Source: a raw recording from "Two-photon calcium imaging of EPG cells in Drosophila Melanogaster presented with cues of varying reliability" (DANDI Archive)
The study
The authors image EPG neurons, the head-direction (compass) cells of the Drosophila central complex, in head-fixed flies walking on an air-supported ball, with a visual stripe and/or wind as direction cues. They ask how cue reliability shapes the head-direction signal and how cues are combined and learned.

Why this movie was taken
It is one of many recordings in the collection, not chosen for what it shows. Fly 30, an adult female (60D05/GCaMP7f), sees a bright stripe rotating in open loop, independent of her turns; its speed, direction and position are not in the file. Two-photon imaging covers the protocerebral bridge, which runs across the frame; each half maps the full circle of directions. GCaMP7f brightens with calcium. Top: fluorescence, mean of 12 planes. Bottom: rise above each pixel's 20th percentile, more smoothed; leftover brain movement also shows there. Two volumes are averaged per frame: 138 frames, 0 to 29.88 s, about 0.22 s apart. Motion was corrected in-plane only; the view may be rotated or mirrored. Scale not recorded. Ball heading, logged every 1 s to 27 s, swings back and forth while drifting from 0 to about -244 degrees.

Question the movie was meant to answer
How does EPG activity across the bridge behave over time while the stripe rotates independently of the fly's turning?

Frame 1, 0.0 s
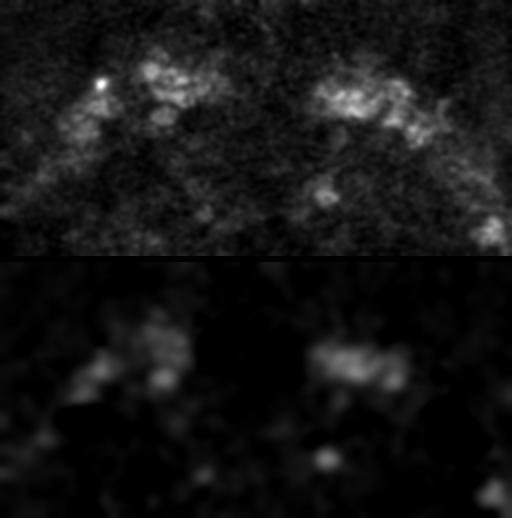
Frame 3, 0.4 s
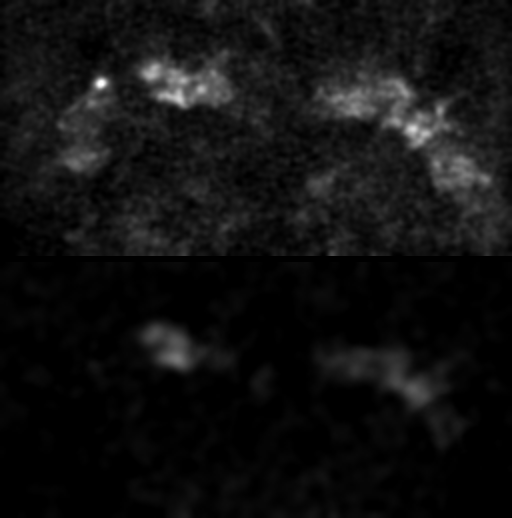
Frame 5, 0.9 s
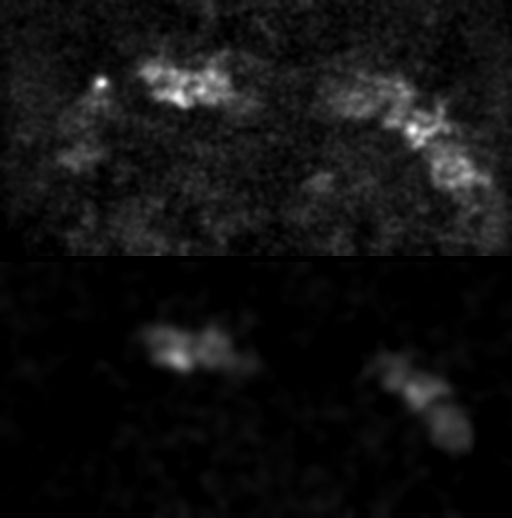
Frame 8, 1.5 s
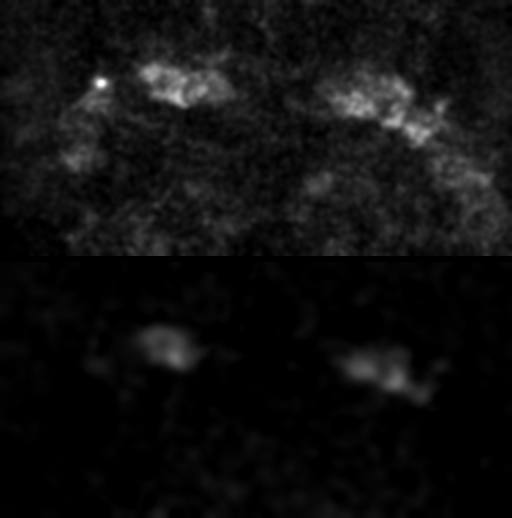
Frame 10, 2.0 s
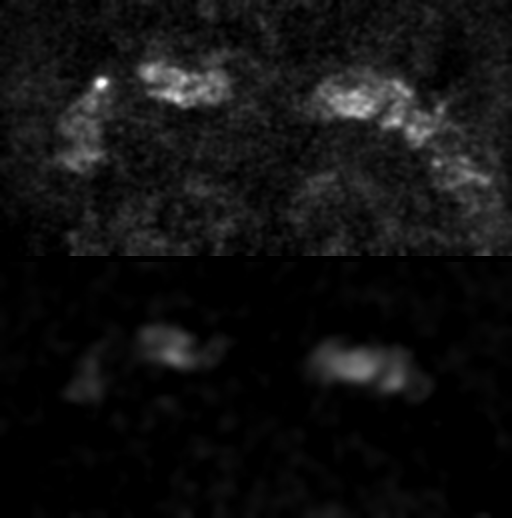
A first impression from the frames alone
Early swings and the final reversal already fall on the beat of the later 2 s rhythm. Seen: in the kymograph this outer glomerulus pulses at about 0.85, 2.8, 4.8, 6.7, 8.7 s and so on to about 27.9 s, roughly every 1.9 to 2.0 s (read by eye, good to about a frame). The first two pulses come before circling begins, yet they fit the same grid. The final pulse, reached by reversal, starts near 29.4 s, close to when a forward turn would have lit it. The 2.0 s pattern in this half also resembles 5.9 s, two periods later, though weaker. Inference: a periodic input, probably the stripe, may already set when the bump visits this heading before circling and after the reversal. That weakens the earlier suggestion that the stripe had not yet started. Caveats: only two early visits and one late one, the first is faint, and a stripe reversal near 29 s would also predict an outer pulse at about this time.

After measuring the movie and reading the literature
Compass activity keeps one beat without full circling
In a fly watching a rotating stripe, compass activity rocked before it began circling and turned back once at the end, yet still reached one spot close to the times set by its steady two-second circling; the stripe is the likely pacemaker, but its position was not recorded.

What cannot be tested comes first: there is no stripe log and no frame after 29.9 s, so the stripe's role and the final reversal stay inferred.

EPG compass neurons hold a bump of activity standing for heading. In this fly it circles the bridge map about every 1.95 s between roughly 2.8 and 29 s. Do the hesitant start and the late reversal already follow that beat?

The timing is real: 3 of 3 events. Pulses between 4 and 28.5 s predict outer-glomerulus visits at 0.85 and 2.79 s, seen at about 0.74 and 2.70 s, and a last onset at 29.47 s, seen at 29.57 s. The phase error changes in whole-turn steps, so the bump backs up and rejoins the beat.

Within this movie the proof is modest. Before 2.6 s the bump mostly stands still (static r 0.70, circling 0.14). The remaining modulation matches the beat at 0.40 against 0.80-0.94 during circling, and does not fix frequency or direction. The 2.6 s pulse is continuous with circling. At the reader's tolerance three hits have p of about 0.09.

A stronger test uses only data after 15.5 s. It predicts the phase of the first 2.2 s within 0.06 cycle in 3 of 3 beating movies, this one and flies 66 and 62. Non-beating movies come that close 19% of the time, so about 0.007 for three, roughly and post hoc. The reverse prediction worked in 2 of 3, failing in fly 62. Two slower open-loop movies and a closed-loop movie have no stable beat.

Could processing make this? Averaging 12 planes and two volumes gives 4.6 frames a second, ample for a 0.5 Hz rhythm, but mixes depths and blurs fast jumps: a backward slide and a jump look alike. Background outside the bridge barely carries the beat (0.037 vs 7.47 on it), so light leak does not explain it. Frame 1 is a start-up shift and was dropped. The 30 s excerpt hides how the reversal ends.

I infer, at about 70%, that the stripe paced the bump from the start, before the bump could follow it. Coincidence with continuity is the main rival. The measured 185-191 deg/s matches neither listed speed of 180 or 200 deg/s. The fly's heading swings at the same rate, so visual pull and stripe-evoked turning are not separated.

The source text cites such trials only for Extended Data Fig. 7, not seen. The nearest opened work, PMC9286743, covers flow and jumps after single cue shifts; phase kept across dropped turns under continuous rotation is what I did not find in print.

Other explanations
1. Coincidence plus continuity in this movie: circling begins at the position held at 2.6 s and 0.87 s is a faint rock. About 15%. For: p of about 0.09 at loose tolerance, early r 0.40. Against: errors about 0.1 s; late-half prediction of the first 2.2 s in 3 of 3. 
2. Stripe began moving near 2 s and early rocking is spontaneous or turn-driven. About 8%. For: heading 0, -1, -20, -73 deg at 0-3 s; a 1 Hz log can miss a rock. Against: same 3 of 3. 
3. Stripe reversal near 29 s, for the late event only. About 5%. For: predicts an outer pulse at about that time. Against: the listed protocol is constant-speed 60 s blocks. Not directly testable: the clip ends. 
4. Artefact. Below 3%. Stripe light leaking into the detector: in this movie off-bridge background at the beat is 0.037 (neighbour median 0.033) versus 7.47 on the bridge; in fly 66 the background is slightly above neighbours (0.085 vs maximum 0.061), small beside 2.38 on the bridge. Start-up shift: removing frames 1-2 or the frame mean keeps the match. 
5. Self-motion alone: the heading rhythm has the same rate; not separable here, and a stripe-evoked rhythm would still be stripe-paced.

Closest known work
Nearest opened: PMC9286743 (passages), a fly ring attractor model where the bump slides for small cue shifts and jumps above about 90 deg, said to match Kim et al. 2017. Same: a cue pulls the bump by flow or jump. Different: single shifts, model. Left as new: a continuous fast rotation with the beat's phase kept across rocking and dropped turns. 
PMC12321575 (passages): same stimulus set; this not found in the text read. 
PMC5440168 (passages): cue jumps can reset E-PG bump position. 
PMC4704792, PMC7753972, PMC8115876, PMC7507644: tried, not open; may contain open-loop tests. PMC4699100: not opened, theory of tracking moving inputs.

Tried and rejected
Circling before 2.6 s: rejected (r 0.14 vs static 0.70). Frequency or direction from early frames alone: not determinable. End pulse as decisive: rejected, truncated and shared with the reversal rival. Window phase-consistency R on its own: rejected as a sufficient measure, since in this movie R is still 0.86 at 155 and 0.84 at 200 deg/s, where the match is negative (r -0.51, -0.52); mean r at zero shift is the better measure (0.86 at 185). Nominal 180 deg/s: r 0.68 here, but about 0 in the two others; 200 deg/s: -0.52 here and 0.03 in both others. The first calculation of p 0.004 assumed uniform phases; replaced by the empirical 0.19 cubed. Decoder sawtooth of about 35 deg not read as biology. Literature searches found no direct report.

